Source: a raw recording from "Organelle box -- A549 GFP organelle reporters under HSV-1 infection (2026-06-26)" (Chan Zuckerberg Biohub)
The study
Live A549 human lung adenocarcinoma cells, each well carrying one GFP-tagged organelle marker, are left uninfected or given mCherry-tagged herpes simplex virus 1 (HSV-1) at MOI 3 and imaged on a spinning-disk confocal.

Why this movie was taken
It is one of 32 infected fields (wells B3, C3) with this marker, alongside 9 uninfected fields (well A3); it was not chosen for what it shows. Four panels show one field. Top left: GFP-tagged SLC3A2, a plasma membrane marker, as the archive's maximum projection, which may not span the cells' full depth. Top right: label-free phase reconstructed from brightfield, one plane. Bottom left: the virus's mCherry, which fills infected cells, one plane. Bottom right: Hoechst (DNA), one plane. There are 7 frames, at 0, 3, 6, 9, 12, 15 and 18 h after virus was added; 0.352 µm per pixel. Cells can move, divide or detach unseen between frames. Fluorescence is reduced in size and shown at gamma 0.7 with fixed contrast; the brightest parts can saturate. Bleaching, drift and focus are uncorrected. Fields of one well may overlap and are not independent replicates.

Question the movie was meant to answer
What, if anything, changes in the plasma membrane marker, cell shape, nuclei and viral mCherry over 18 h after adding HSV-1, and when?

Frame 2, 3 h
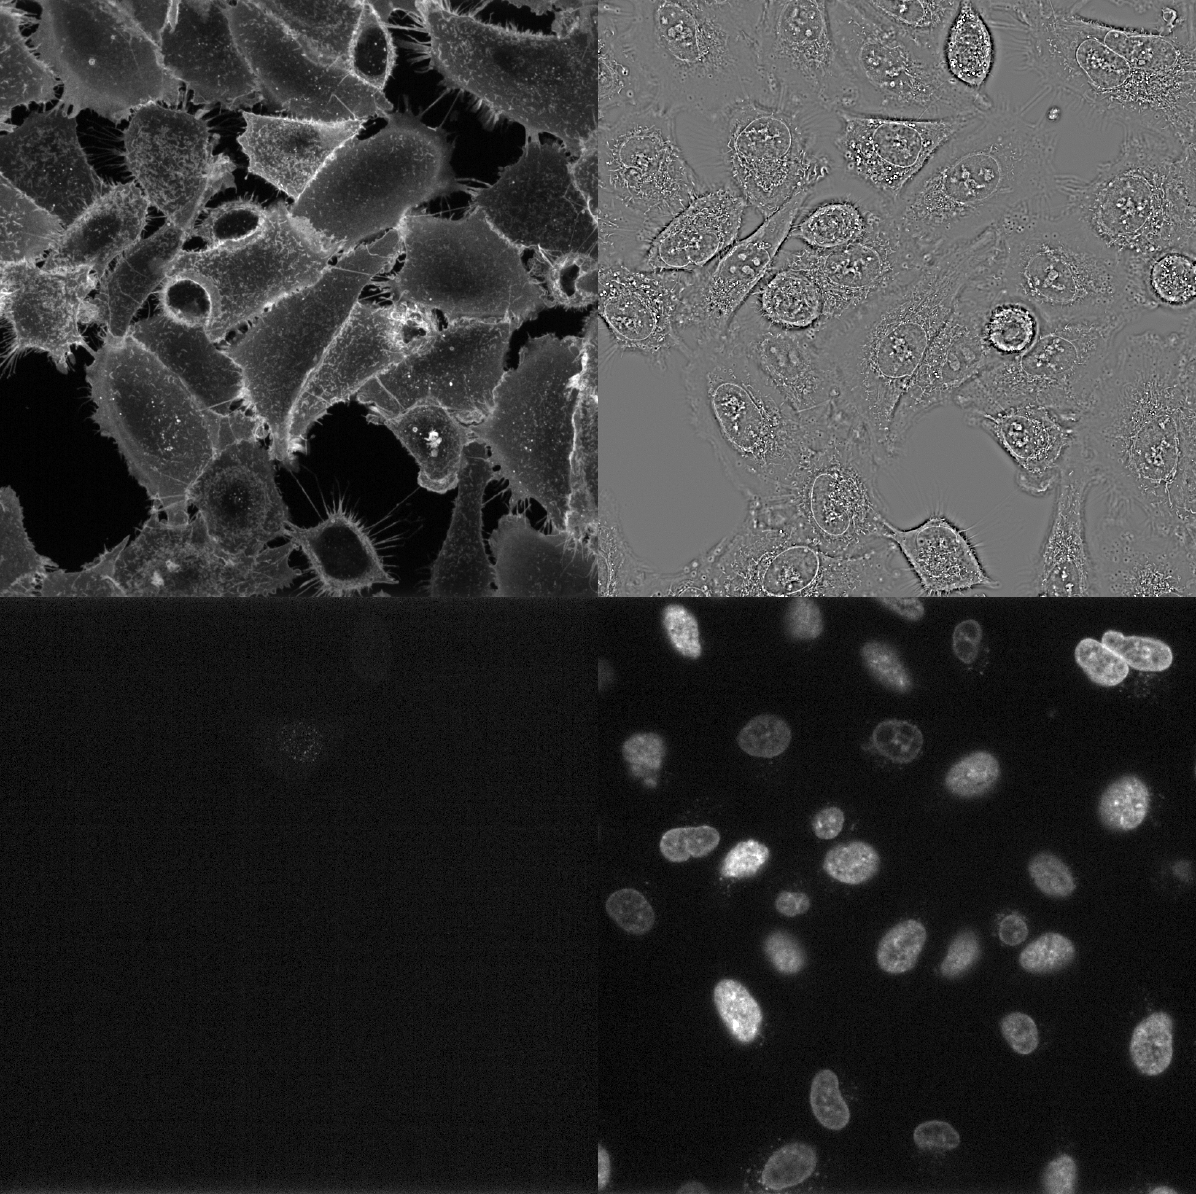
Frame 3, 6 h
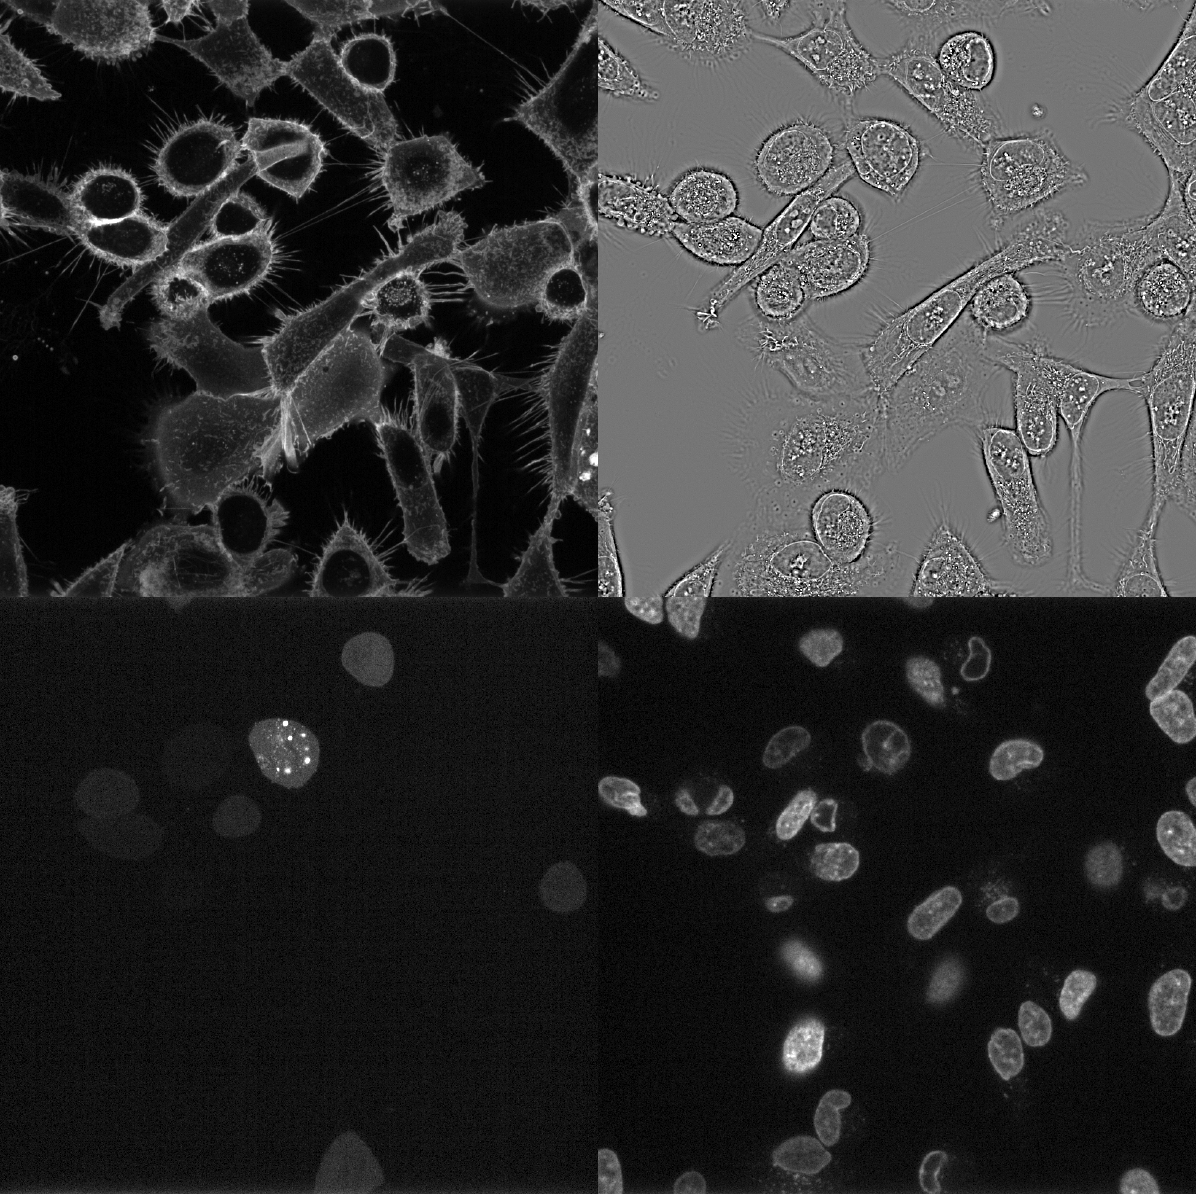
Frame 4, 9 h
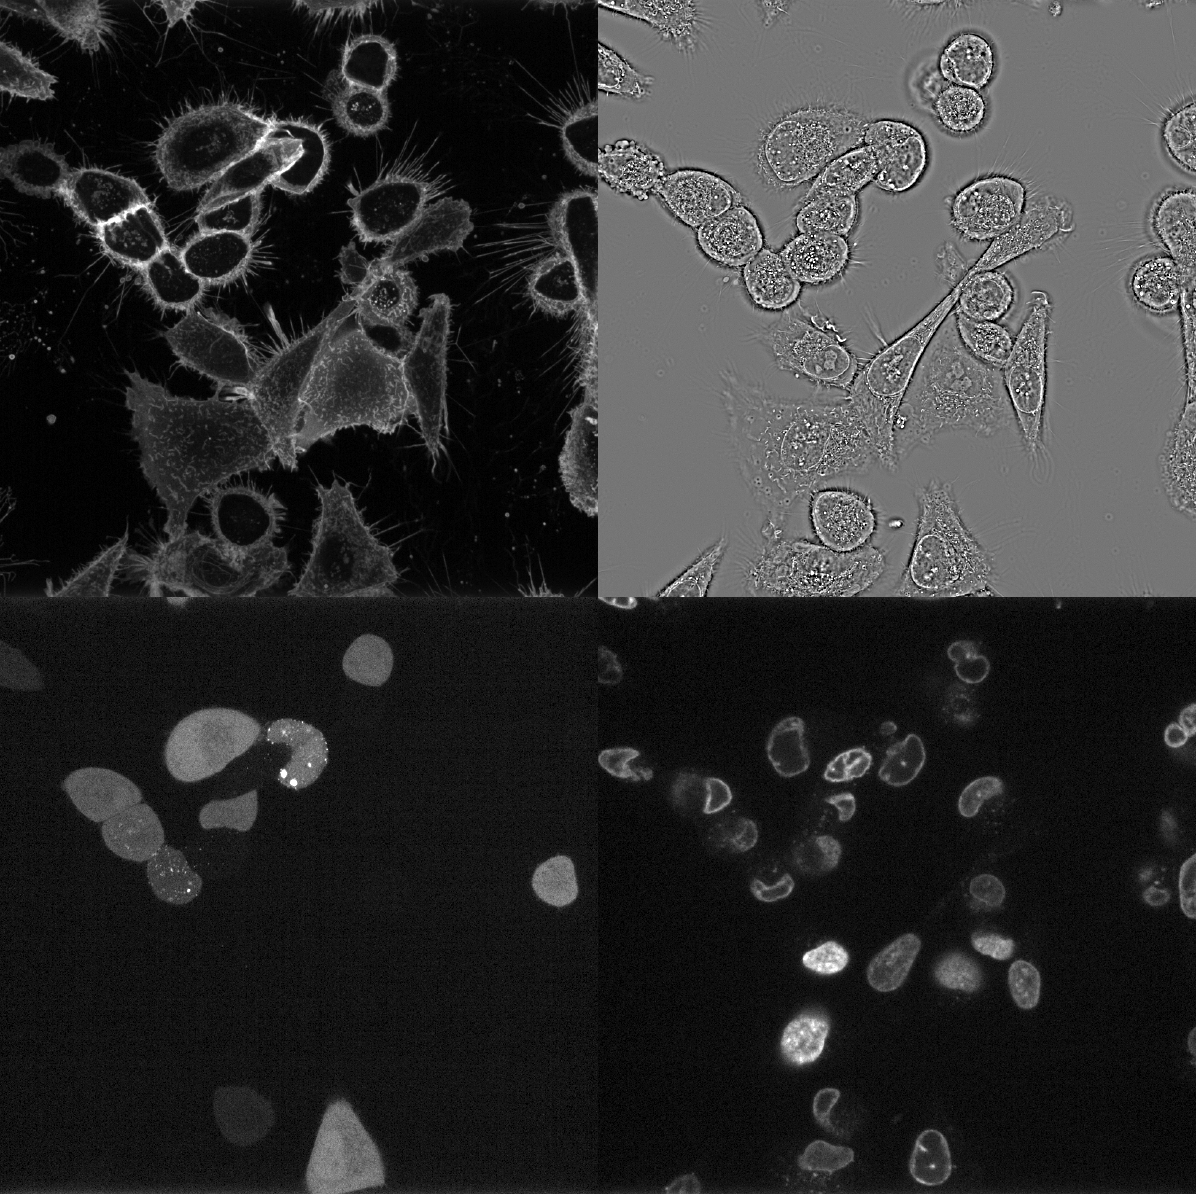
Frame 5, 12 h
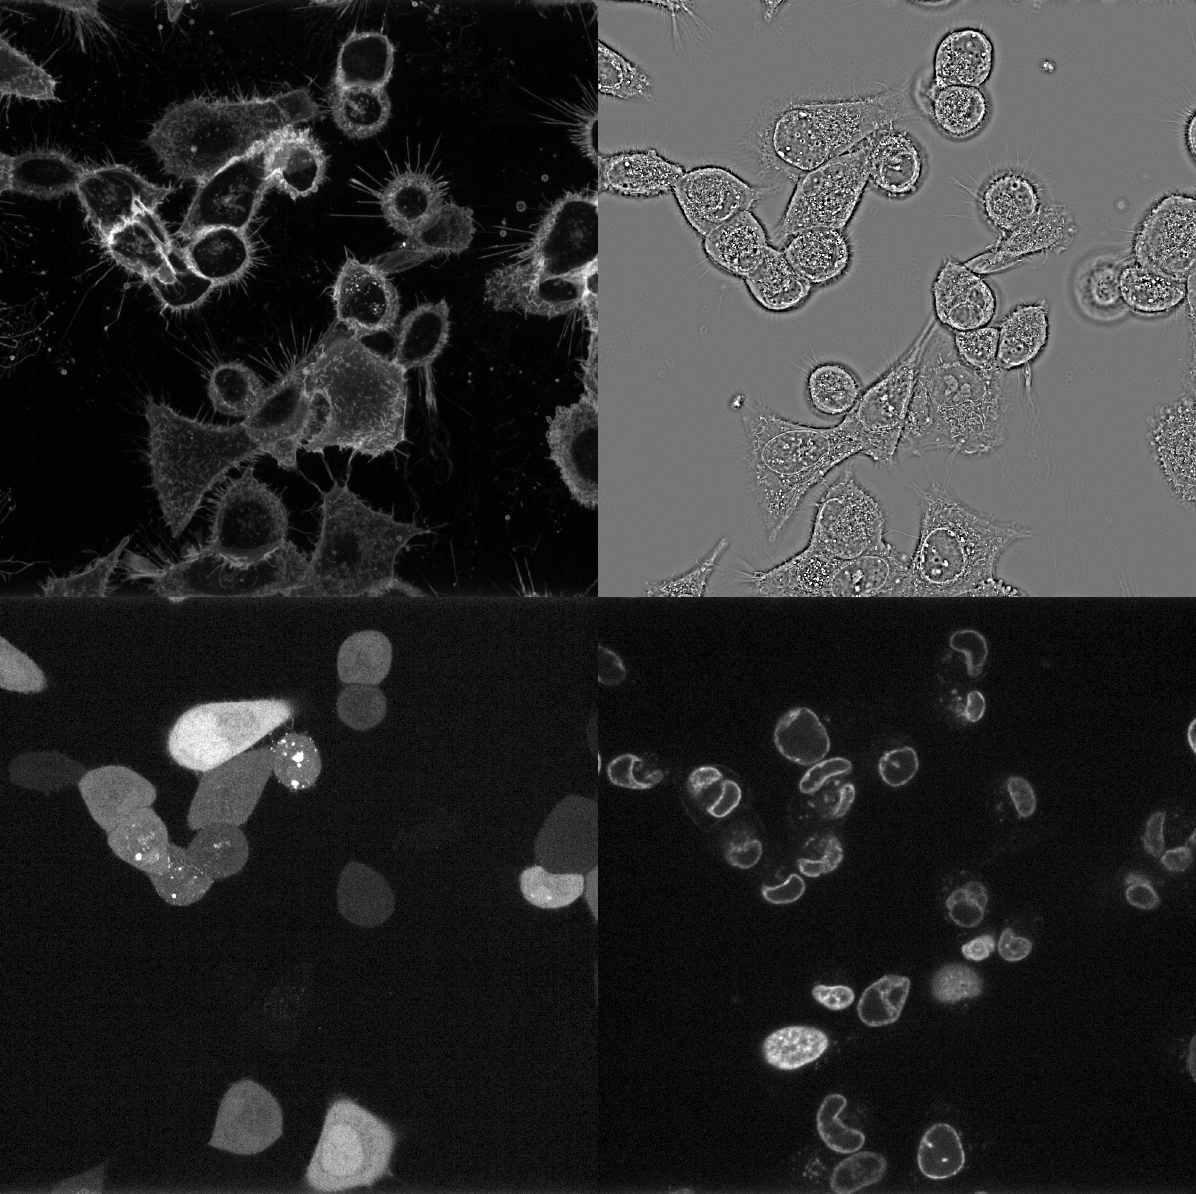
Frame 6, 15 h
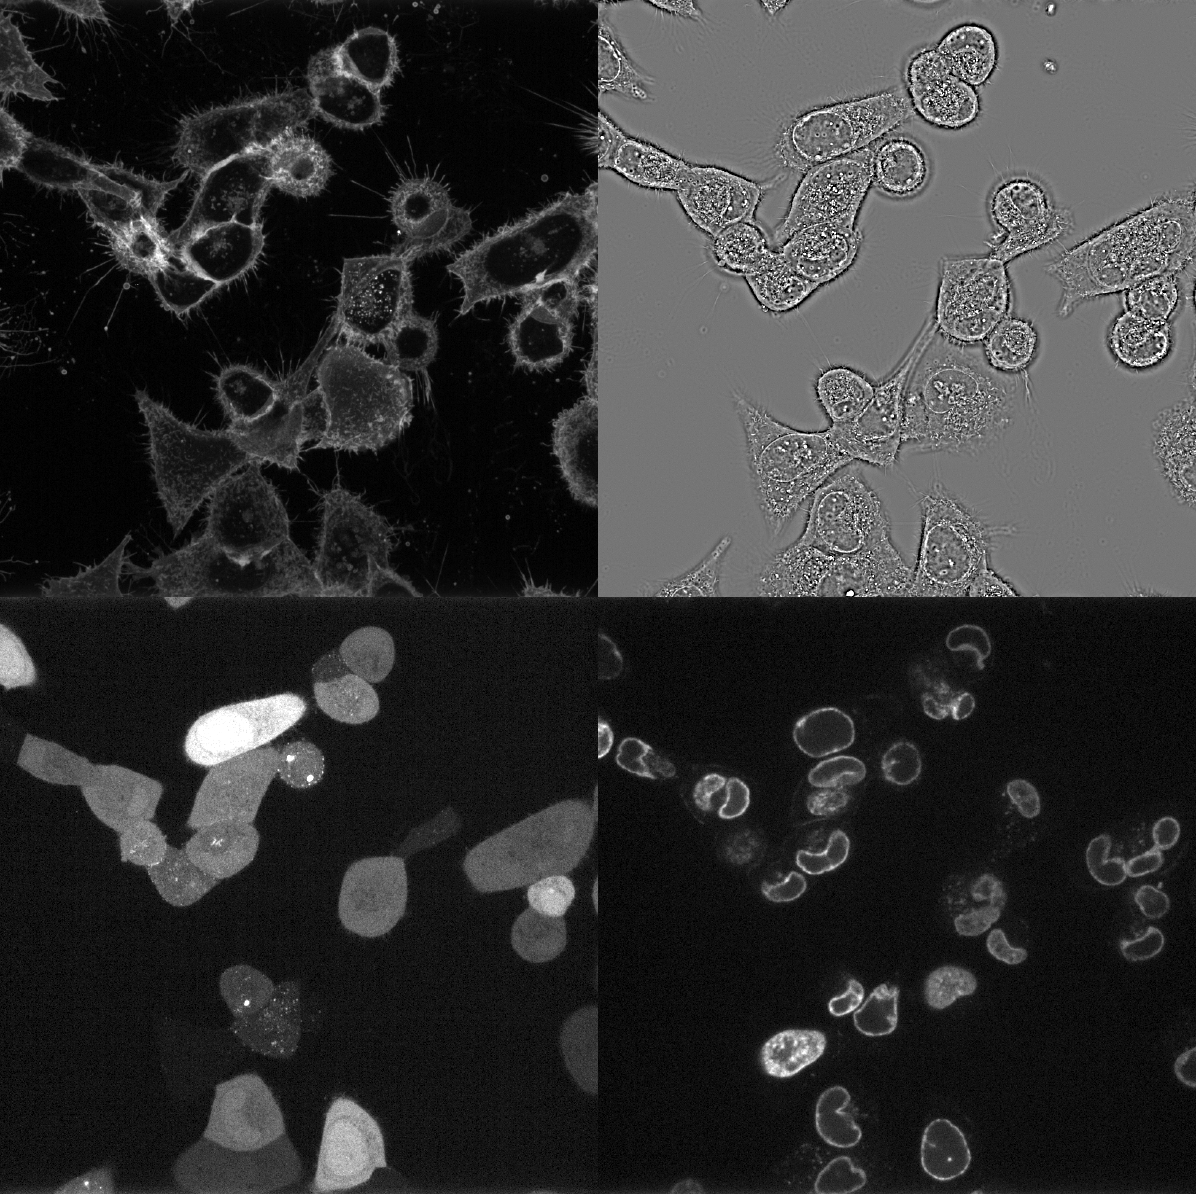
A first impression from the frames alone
Two forms of viral mCherry: smooth and bright in some cells, grainy with bright puncta and a dim diffuse pool in others. The background says mCherry fills infected cells, yet some cells show discrete bright puncta. The angular cell is already grainy over its nucleus at 3 h, has large puncta at 6 h and keeps them to 18 h. It is among the earliest positives but is overtaken by its smooth neighbour, which is barely detectable at 6 h and brightest from 12 h. Late cells also switch on in a grainy form, so the pattern is not tied to clock time. Possible explanations are reporter aggregates, lysosomal or autophagic capture of mCherry, engulfed infected debris, or a stalled infection whose soluble reporter does not build up. A distinct infection course is inference; puncta beside a lower diffuse level are seen.

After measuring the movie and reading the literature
Viral red label: specks or smooth glow
In about one in five scored nuclei of herpes-infected lung cells the virus's red label forms bright specks, more often over the nucleus than chance would give but not only there, while in most it stays smooth; what the specks are was not tested.

The first reader saw two forms of viral mCherry, and both are there. At 18 h, 20 of 93 positive nuclei were punctate, 9 intermediate and 64 smooth. Both forms occur in all four infected fields opened, from two wells; two uninfected fields gave 2 stray detections in 14 frames. These are nuclei, some from binucleate cells, in possibly overlapping fields.

What the specks are is untested: there is no capsid, lysosome or replication label, no mCherry z-stack and no named construct.

The focal cell suggests nuclear bodies. At 3 h, 18 of 18 specks were in the nucleus, and 24 of 25 and 14 of 14 with other detectors. Its bodies then became fewer and larger, with dots at the cell edge. I tested whether this is general, without selecting on the nucleus. It is only partly so. Over 25 onset groups, 119 of 185 specks were nuclear; the median was 75% against 46% expected (p=0.010), but 8 of 25 groups were not above expectation, 3 had none in the nucleus, and only 9 reached 80%. C3_12 at 6 h gave 2 of 29. Some groups were visibly mis-assigned. In 8 followed groups the largest body grew in 6, while counts fell in 5, were unchanged in 1 and rose in 2.

Class mostly persists: 43 of 57 links leaving punctate and 122 of 135 leaving smooth kept their class. This concerns bright nuclear specks only. Implants at 1.6 times the diffuse level were found in 143 of 146 nuclei, but at 1.2 times in 17, and saturation hides many in bright nuclei.

The 'stalled infection' idea is weak. The focal diffuse level rose from 26 to 291 by 9 h and then plateaued. The smooth neighbour did overtake it. But medians at 18 h were 247 and 286 (p=0.051), and the DNA rim measure did not differ.

Single-plane mCherry excludes a projection artefact for the specks, but not overlap within the plane's thickness, and size reduction can merge specks.

I put a structural-protein fusion first at about 50%, with lysosomal capture at about 20%. The nearest print is tagged-VP26 HSV-1, with single, grainy and aggregate nuclei (PMC3432071); VP26-mCherry HSV-1 has been filmed with Hoechst (PMC8673650). Merging ICP4 compartments would also give fewer, larger bodies (PMC8123221). What is left as new is small: the two forms side by side from one stock in live A549 cells. Construct sequencing and VP5, LC3 and ICP8 labels would decide.

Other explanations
1. Lysosomal/autophagic capture or engulfed debris as main cause (about 20%, raised from 10%). For: 66 of 185 onset specks outside the nucleus; groups with 0/4, 0/5, 0/4, 4/9 and 5/14 nuclear (some mis-assigned); perinuclear clusters outside the in-plane nucleus. Against: 9 of 25 groups at least 80% nuclear; focal specks appear with the first detectable reporter. Test needed: lysosome/LC3 label. Some cells may have this and others nuclear bodies.
2. Immediate-early or tegument fusion (ICP4, ICP0, VP22, VP16 type; about 12%). For: seen by 3 h. Against: most cells show no focal stage, though 3 h sampling could miss one. Test: construct identity.
3. Free mCherry aggregating or entering viral nuclear condensates (about 8%). For: ICP4 compartments merge, fall in number and grow at 6-9 h (PMC8123221), so coarsening does not separate this from the best explanation. Against: edge dots; compact bodies.
4. Stalled infection with little soluble reporter (about 5%). For: focal diffuse level plateaus from 9 h; one B3_7 cell stays at 19-56 from 12 to 18 h. Against: focal level rose 26 to 291 first; 18 h medians 247 vs 286, p=0.051; similar DNA rim. Test: late-gene stain.
5. Imaging artefact (about 5%). Against: 2 detections in 14 control frames; no GFP or Hoechst excess at 401 specks (0.83, p=0.19; 0.90, p=0.11). It can still produce single false onset groups and blur nuclear assignment.

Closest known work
NEAREST, opened in passages: PMC3432071. FP-tagged VP26 HSV-1; nuclei none, single, grainy or aggregate; a GFPVP26/gDmRFP strain has aggregates in 25% of nuclei at 6 h and 70% by 10 h; mRFP fewer; HeLa and RPE more than Vero. Same: specks and large nuclear bodies, varying between cells. Differs: known construct, fixed-cell time course. Left as new: only that live A549 cells given one mCherry stock show both forms side by side, with most links keeping their class.

PMC4664988 (opened, passages): VP26 fusion aggregates depend on tag dimerisation and expression; recombination near VP26 may alter expression. Differs: no live two-form time course in the passages read.

PMC8673650 (opened, passages): HSV-1 VP26-mCherry with Hoechst, spinning disk, Vero, 4-12 h; capsids in chromatin-poor regions. Differs: construct known; no smooth/punctate split in the passages read.

PMC8123221 (opened, passages): EYFP-ICP4 compartments fuse and grow. Also explains fewer, larger nuclear bodies.

PMC10374626 (opened; words VP26, mCherry, punct gave no match). Not opened, abstracts only: PMC6570482, single-cell HSV-1 heterogeneity; PMC4256261, PRV particles at the plasma membrane.

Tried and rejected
- My earlier claim that first specks are almost all nuclear rested on one cell. A check tested it over 25 groups and narrowed it to a nuclear excess with exceptions.
- The classes in checks are scored inside nuclei, so they cannot show that specks are nuclear, and cells with only cytoplasmic specks count as smooth. Class stability means nuclear contrast only.
- The earlier 146/146 implant control used bright specks (2.5x). A check shows that specks at or below 1.2x are mostly missed, and many above diffuse 300. Faint-speck cells may be called smooth; bright late cells may leave the punctate class by saturation.
- Whole-field late counts, 27-45% nuclear and near the nuclear area share: noisy, including edges of bright cells; they do not support late nuclear enrichment.
- Edge dots: the focal-cell masks and others leaked and are unusable. Valid masks: 3 punctate cells with 10.4 and 8.6 (same cell, 15 and 18 h), 4.8 and 1.3 dots per 100 px; smooth cells 0-1.2. Hand-picked, and the threshold scales with diffuse level, which favours dim cells. Supportive only.
- Automatic 3 h cell mask merged with background.
- Phase excess at specks p=0.013 over 401 non-independent specks: not relied on.
- Lower diffuse pool as a rule: p=0.051, not shown.
- Raw-data processing: mCherry, Hoechst and phase are single planes, so max projection did not create the mCherry specks; GFP is a projection, so GFP overlap is weak. Plane thickness can put a cytoplasmic speck over the nucleus or miss a tilted nucleus. Size reduction can merge specks, gamma and saturation distort contrast, and rounding between 3 h frames can mimic coarsening.

